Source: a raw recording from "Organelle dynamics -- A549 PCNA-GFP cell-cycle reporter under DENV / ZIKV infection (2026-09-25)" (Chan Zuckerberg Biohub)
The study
Live A549 human lung adenocarcinoma cells with endogenously tagged PCNA-GFP, a cell-cycle reporter that marks DNA replication foci in S phase, were filmed uninfected or infected with Dengue or Zika virus at MOI 5 (70,000 cells seeded per well) on the mantis correlative label-free and light-sheet microscope.

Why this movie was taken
It is one of 33 fields of the uninfected control, well C2, for comparison with Dengue (C3) and Zika (C4). It was not chosen for what it shows and may be uneventful. Left: PCNA fluorescence (white), the archive's projection, which may not span the cells' whole depth; reduced in size, gamma 0.55, fixed contrast, brightest parts can saturate. Right: label-free phase of the same field, one plane. 91 frames, 30 min apart, from 3 to 48 h after the other wells were infected; no virus is listed for this well. 0.227 µm per pixel. No correction for bleaching, drift or focus. No channel reports infection; virtual-stain channels are not shown. Fields of one well can overlap, so they are not independent replicates.

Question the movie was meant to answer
Without virus, how do PCNA-GFP signal, cell number, shape and position behave over these 45 h, as a baseline for the infected wells?

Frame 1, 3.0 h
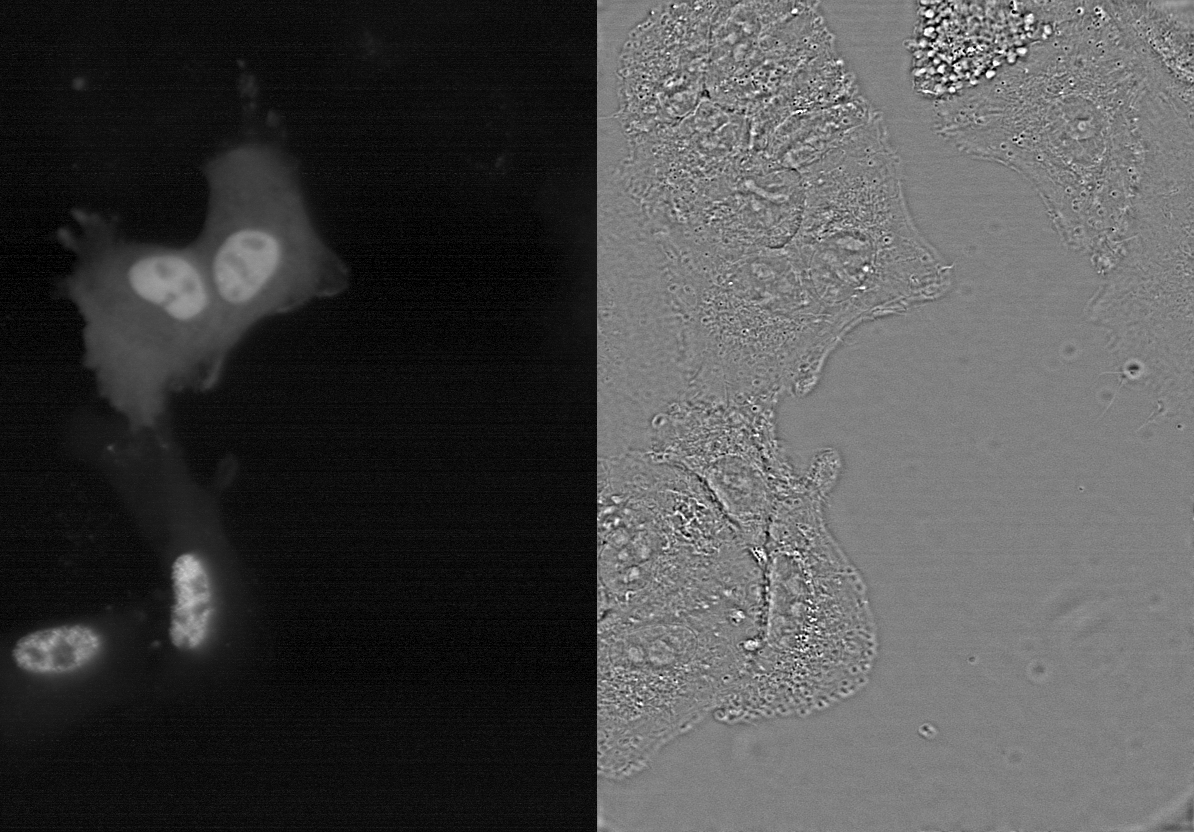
PCNA is the ring-shaped clamp that encircles DNA and tethers polymerases at replication forks, so in these A549 lung carcinoma cells PCNA-GFP reports cell-cycle stage. In G1 and G2 it is known to spread evenly through the nucleoplasm, sparing nucleoli; in S phase it gathers into foci whose pattern changes as replication moves from early- to late-replicating chromatin; at mitosis it disperses through the cell. With no virus, this well asks how cells cycle, move and survive by themselves.

The culture is now asynchronous and subconfluent. Two lower nuclei are replicating DNA, their PCNA clustered into many bright foci with little left in the cytoplasm. The two adjacent nuclei above them carry smooth PCNA with dark nucleolar gaps, so they are outside S phase, in G1 or G2; one frame cannot say which. They share an evenly labelled cytoplasm with no clear border, and may be sisters or one binucleate cell.

Phase shows many more cells than PCNA does, so most neighbours have little or no detectable tag and cannot be staged. The cells form spread, adherent islands with thin lamellae facing open substrate, which is still a little under half of the field. One cell at the top is packed with refractile granules or surface blebs; one frame cannot say whether it is stressed, dying or simply not yet spread.

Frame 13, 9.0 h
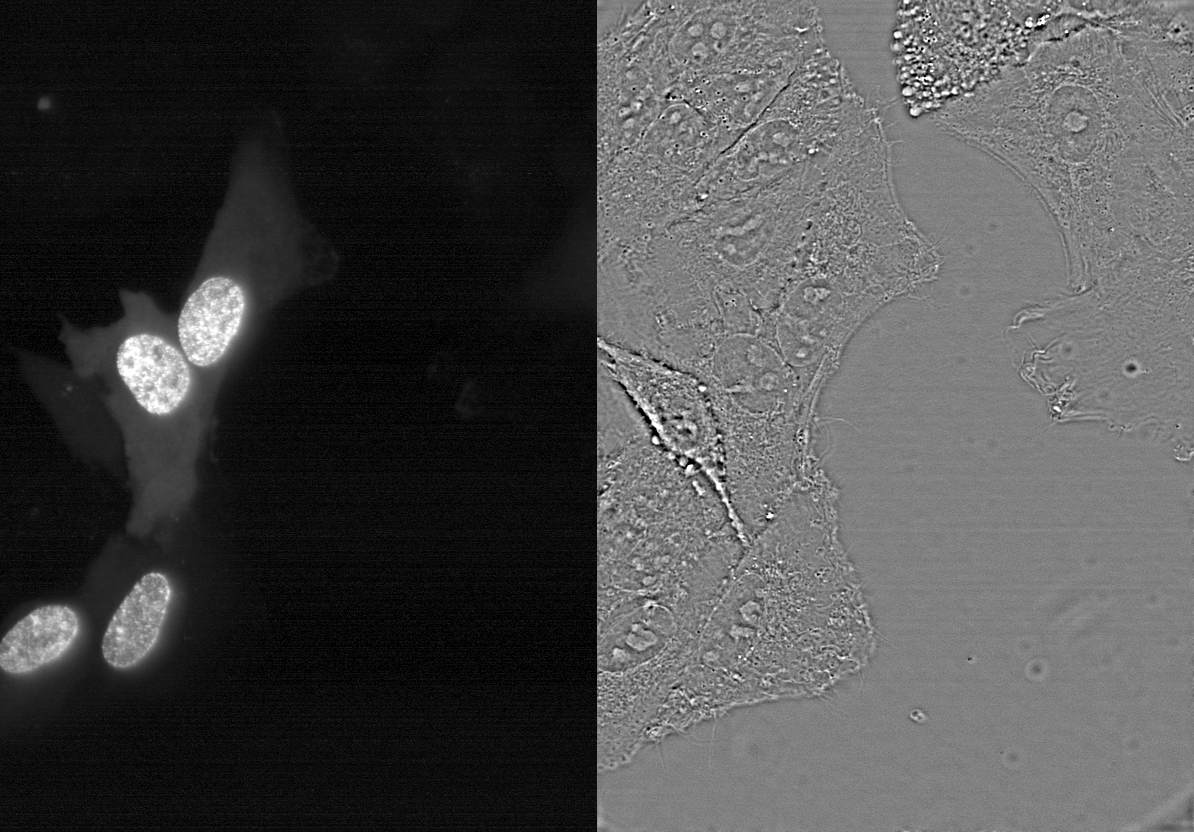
The upper pair has crossed from G1 into S phase, which settles the stage left open at 3 h. PCNA in the right-hand nucleus gathers into foci by 3.5 h and in its neighbour by 4.5 h, as clamps are loaded at newly fired origins. Nuclear PCNA then roughly doubles and both nuclei enlarge by about a fifth, probably through synthesis, import and retention on chromatin. The close but staggered entry favours two sister cells over one binucleate cell, since nuclei sharing cytoplasm usually start replication together; the border between them is still unclear.

The lower two nuclei are further on: coarse clusters give way to finer, more even foci, with sparse brighter spots by 8–9 h in the right-hand one. This fits a shift toward later-replicating chromatin, though neither has left S phase.

A cell in the lower island, at most weakly labelled, divides: it domes up at 7 h, is two rounded bodies at 7.5 h, and both have flattened back into the sheet by 8 h. Cells without visible tag are therefore cycling too, so missing PCNA signal does not mean quiescence. Another such neighbour narrows into a spindle between the islands, the labelled cells reshape their protrusions, and the granular cell persists.

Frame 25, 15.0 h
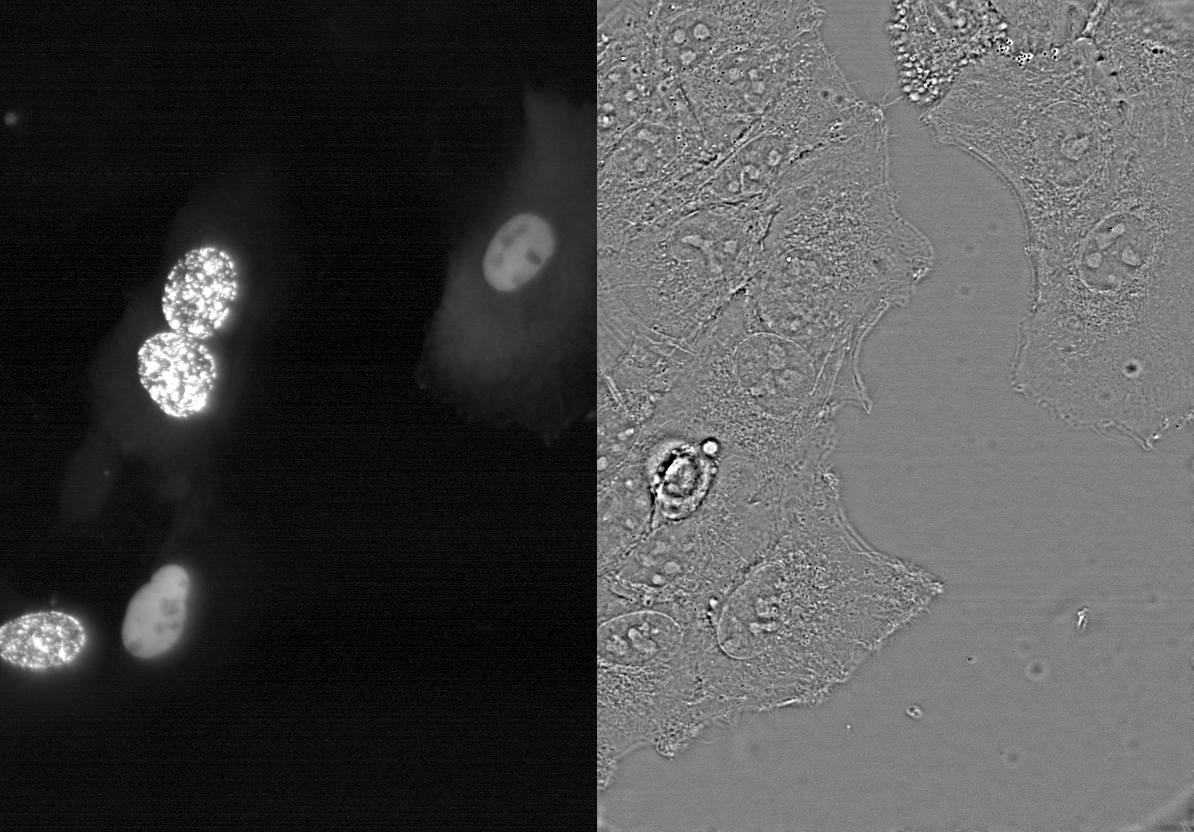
The lower right-hand cell finishes replicating its DNA and enters G2. Its PCNA condenses into fewer, coarser foci from 11 to 13 h, as expected when the last, late-replicating heterochromatin is copied, and by 14 h is smooth with dark nucleolar gaps, as clamps are unloaded. It was already replicating at 3 h, so its S phase lasted at least 10 h. Its left neighbour still has foci, now brighter and sparser.

The upper pair moves in near-parallel from fine foci to large bright clusters by 14–15 h, about 10–11 h after entry, probably mid-to-late S, while its cytoplasmic pool fades. This synchrony weakens my argument for two sisters; one binucleate cell remains possible.

A labelled cell crawls in from the right behind a ruffling lamella. Its smooth nuclear PCNA and obvious cytoplasmic pool suggest G1, but G2 is not excluded.

The spindle-shaped cell probably divides. It shortens and blebs from 10 h, is a smooth sphere at 11.5 h and two equal rounded bodies at 12 h, the sequence of mitotic rounding and cleavage. Its daughters do not respread like others here: by 14–15 h they are crowded into one refractile, blebbing mass, so they may be stressed or lack room to attach.

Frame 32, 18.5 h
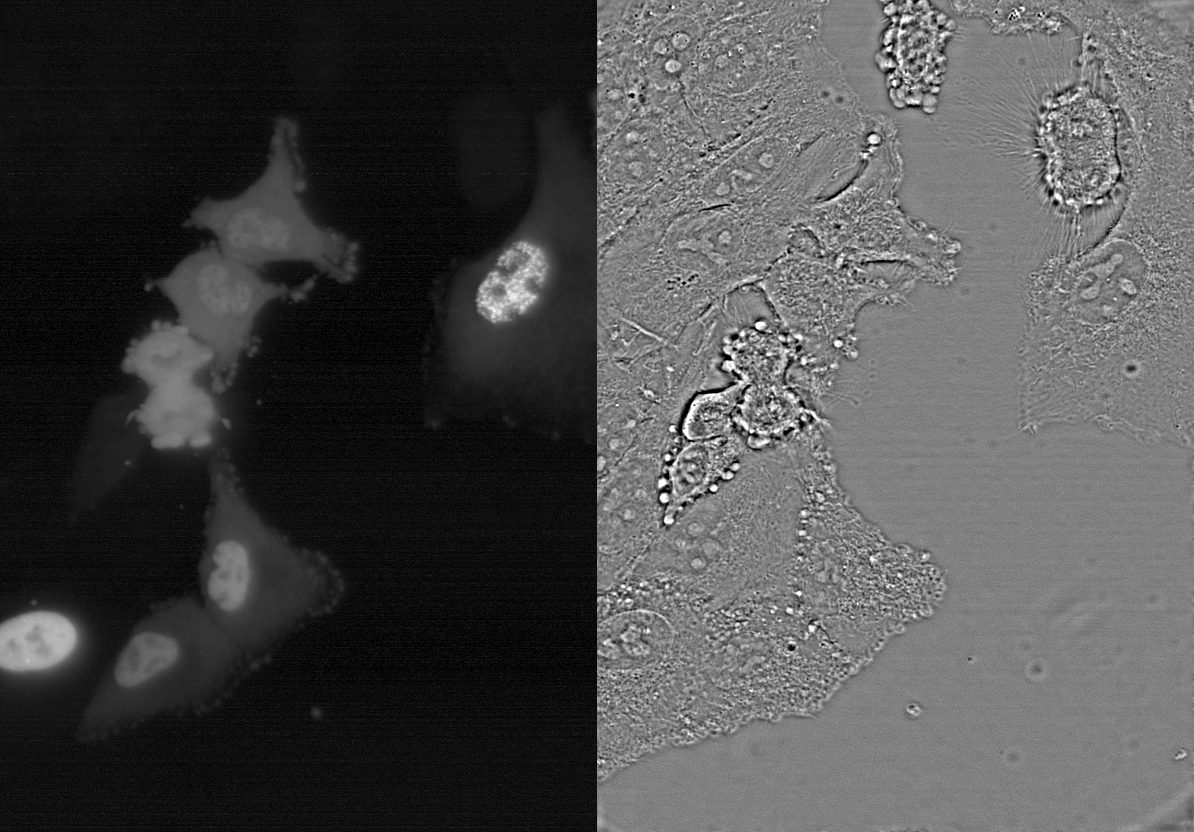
The upper pair completes the cycle and settles an open question: these are two cells, not one binucleate cell. Their late-replication clusters sharpen through 16 h and are gone by 16.5–17 h as clamps unload, about 12.5–13 h after S entry, and G2 lasts only 1–1.5 h. At 18 h each rounds up separately and its PCNA spreads through the whole cell. The upper one excludes PCNA from a bar, probably its metaphase plate. By 18.5 h it has two spreading daughters whose nuclei are beginning to reconcentrate PCNA, while its partner, which entered S later, is blebbing around a cleavage furrow.

The lower right cell, in G2 since 14 h, rounds by 17 h and has two flattening daughters by 17.5 h. Its left neighbour loses its foci and enters G2. The incoming right-hand cell was in G1: it forms foci by 17.5 h.

The refractile mass resolves again into two apposed cells, as expected of two daughters that have stayed compact. The granular top cell pulls into a smooth sphere at 17.5 h and is blebbing and elongating again by 18.5 h, so it is alive and possibly passed through mitosis at the field edge. A dimly labelled cell at upper right rounds on retraction fibres, perhaps entering mitosis.

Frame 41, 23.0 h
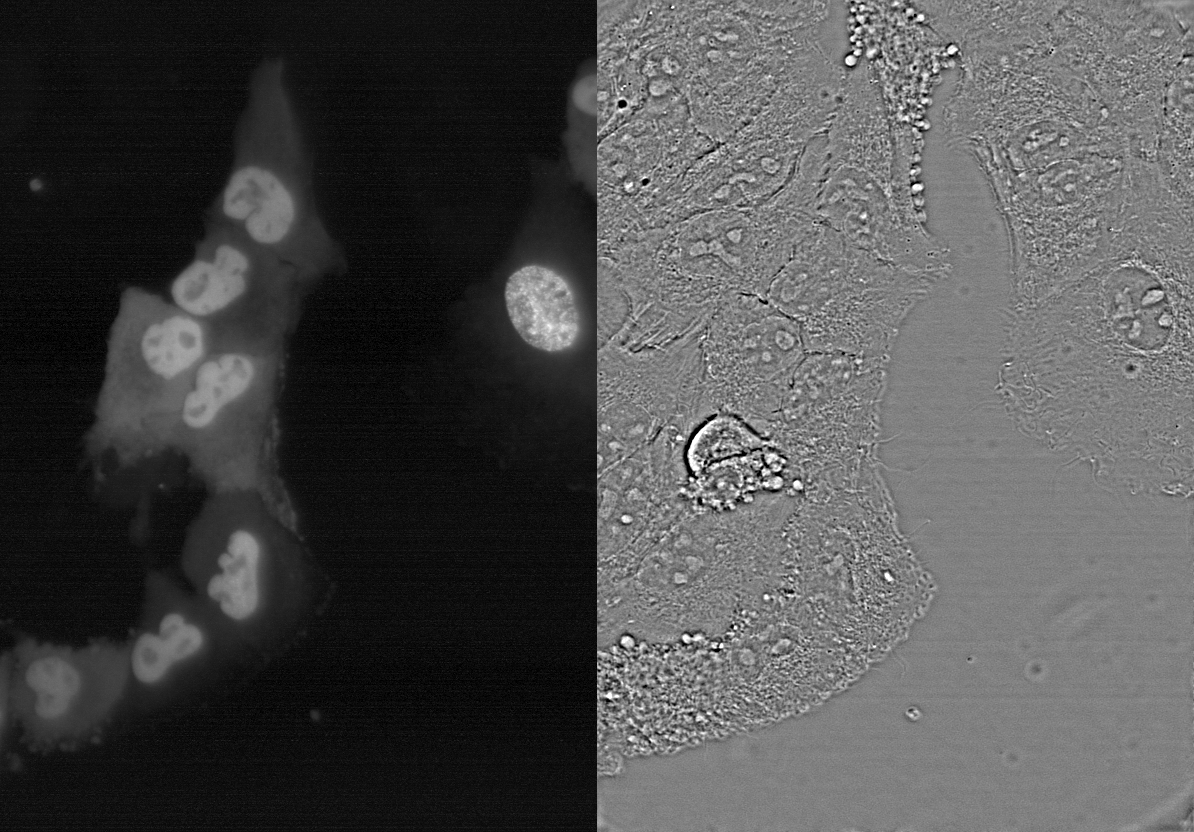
The six daughters settle into G1. The upper partner finishes cytokinesis: by 19 h its two daughters are spread, and by 20 h PCNA fills both nuclei around dark nucleoli, consistent with re-import after envelope reassembly. No daughter forms foci by 23 h. Several of their nuclei become deeply lobed, probably from tension or crowding as the cells spread.

The lower left cell stays in G2 through 21.5 h. Its PCNA floods the whole cell at 22 h as it enters mitosis, and by 23 h a re-formed nucleus is visible, with a probable sister at the field edge. The right-hand cell, about 6 h into S phase, replaces coarse clusters with finer, more widespread foci. The dim rounded cell flattens by 19 h, and two close nuclei there now suggest it divided.

The apposed daughters have not flattened about 11 h after separating, and one is blebbing. Failure to respread suggests stress or poor adhesion, but both persist as separate, attached bodies, so death is not shown. Both islands spread, narrowing the gap between them.

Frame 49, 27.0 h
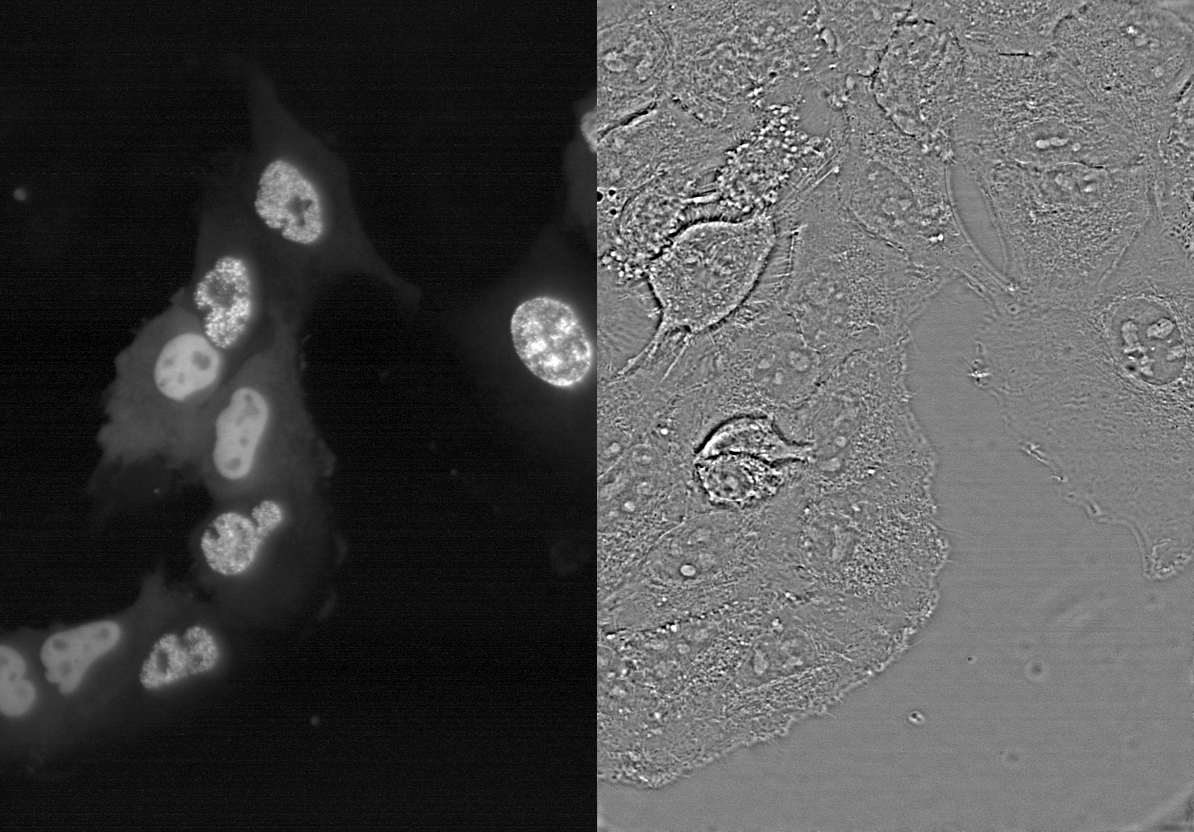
Daughter cells begin a second round of DNA replication, completing the culture's first directly followed cycles. One daughter of the lower right mother loads PCNA into foci by 23.5 h and its sister by 24.5 h, a G1 of about 6–7 h. The top nucleus follows by 24 h and the next, probably its sister, by 26.5 h. The two below keep smooth PCNA and more cytoplasmic pool, so they are still in G1. They are probably the later-dividing partner's daughters. Added to the earlier S and G2 timings, this gives a cycle of about 20–22 h. Lobed nuclei replicate in every lobe, so lobing does not block S entry.

The right-hand cell builds large clusters by 27 h, about 10 h into S, the same tempo as the earlier pair.

Unlabelled cells of the upper island divide as well. One is a smooth sphere at 25.5 h and two blebbing bodies at 26 h; a neighbour rounds at 26 h and is two granular, flattening cells at 26.5 h. A third contracts onto retraction fibres by 27 h, probably rounding for mitosis in turn.

The islands touch through a thin process, enclosing a small bare pocket. The two compact daughters stay pressed together, one curved around the other.

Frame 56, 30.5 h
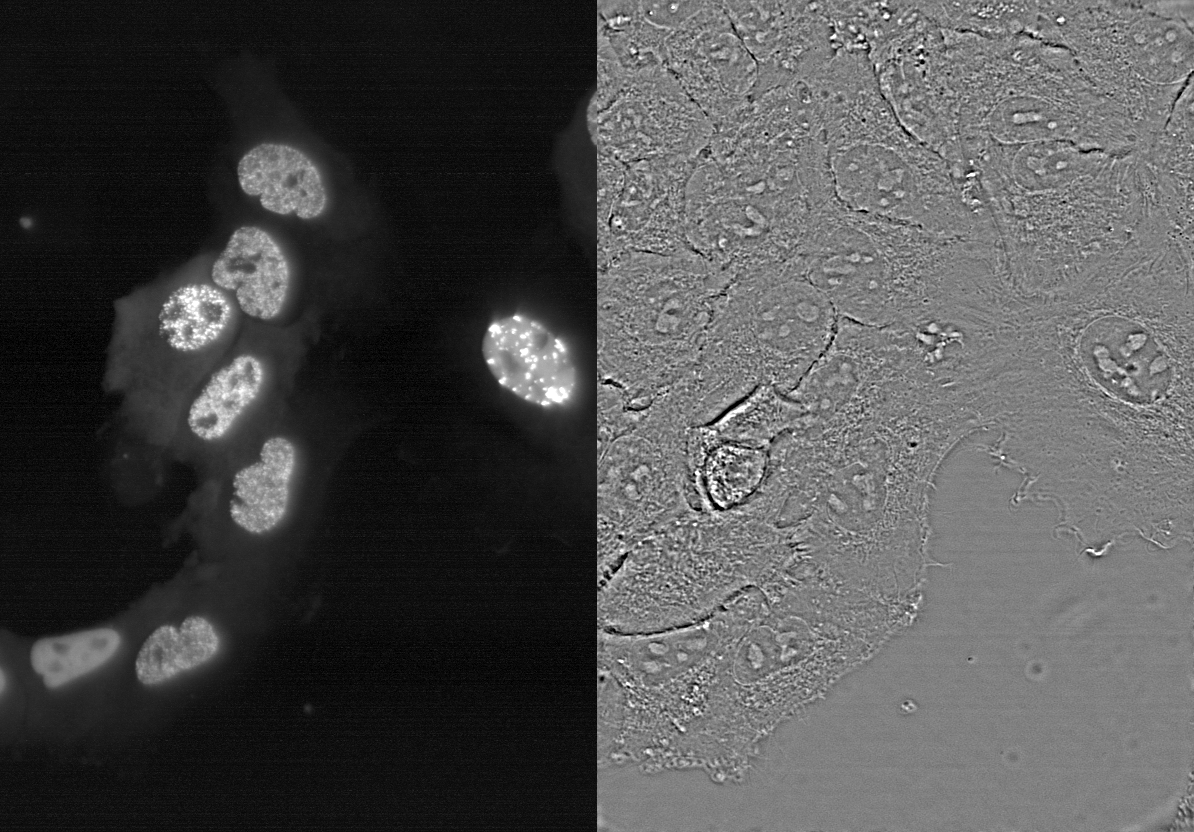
The last two G1 daughters enter S phase, so sister pairs are separating by G1 length. The elongated nucleus loads PCNA into foci by 29 h and its round neighbour abruptly between 30 and 30.5 h, while its cytoplasmic pool is still visible. If they are the later-dividing partner's daughters, their G1 lasted about 10–12 h, against 5.5–8 h in the other pairs, so my 20–22 h cycle is too short for them. The four earlier starters now carry finer, more even foci in larger nuclei. The lower-left daughter still shows smooth PCNA, probably in G1 since its birth near 23 h.

The right-hand cell nears the end of S: by 30.5 h, about 13 h after entry, it has sparse bright clusters, many at the nuclear rim where late-replicating heterochromatin often lies, and a smooth nucleoplasmic pool returns as clamps unload.

The islands merge and close the bare pocket, leaving less than a quarter of the field uncovered. The contracted upper cell has flattened by 27.5 h, and by 29–29.5 h two nuclei lie side by side there, so it probably divided. The compact sisters persist, one with a clear nucleus, as two adjoining cells rather than one inside the other.

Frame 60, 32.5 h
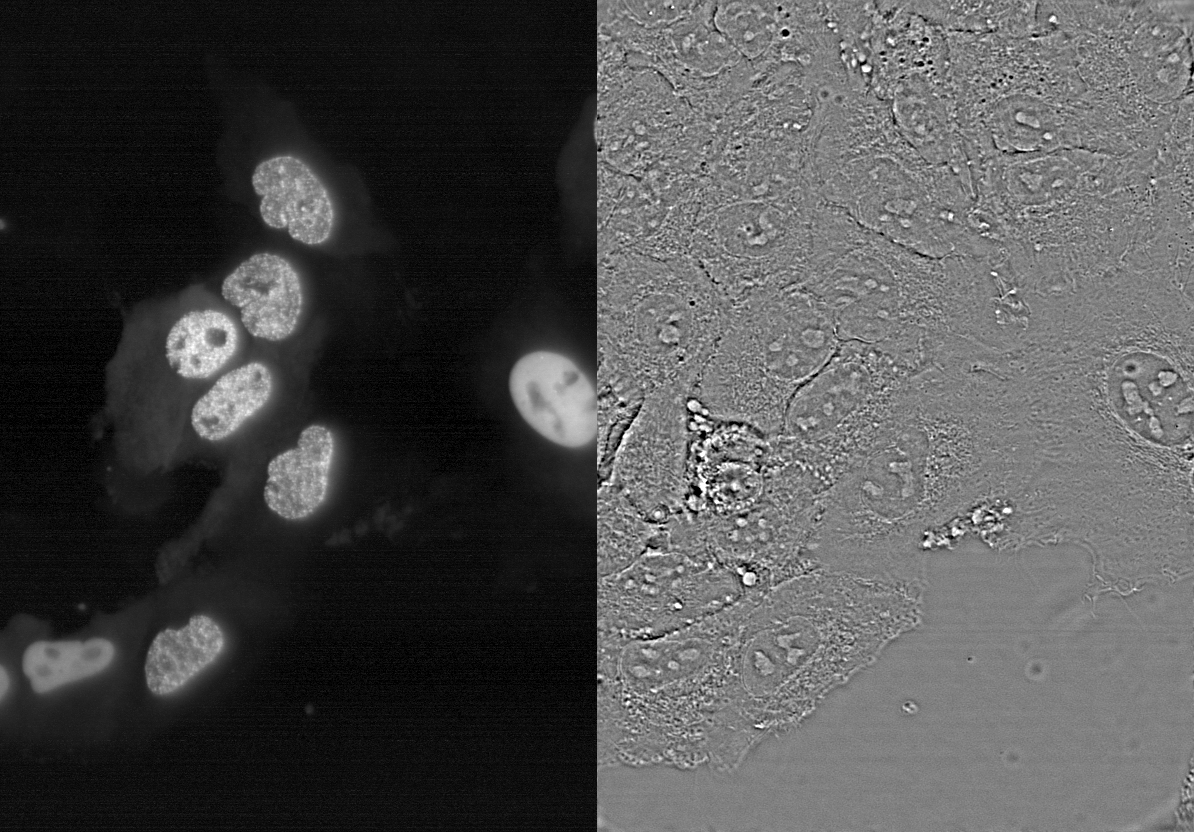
The right-hand cell finishes S phase and enters G2. Its rim clusters shrink to a few pinpoints by 31 h and are essentially gone by 31.5 h, leaving smooth PCNA around dark nucleoli. Clamps are probably unloading into the nucleoplasm as the last heterochromatin is copied, since the diffuse pool brightens as the foci vanish. Its S phase lasted about 14 h, close to the 12.5–13 h of the earlier pair.

The round late starter exchanges coarse foci for a finer, denser mesh within two hours of S entry, and its elongated neighbour softens similarly. The four earlier starters keep fine foci; in the top nucleus some collect along the rim and folds, probably marking mid S. The lower-left daughter stays smooth, so if it is in G1, that has lasted over 9 h.

An unlabelled cell just below the compact sisters divides: it contracts onto retraction fibres at 31 h and by 31.5–32 h has flattened into two cells with separate nuclei. A larger neighbour domes up from 31 to 32 h and is flattening by 32.5 h, perhaps another division. The compact sisters bleb while they are jostled, but both remain. The islands' junction advances, narrowing the bare inlet behind a crumpled, ruffling margin.

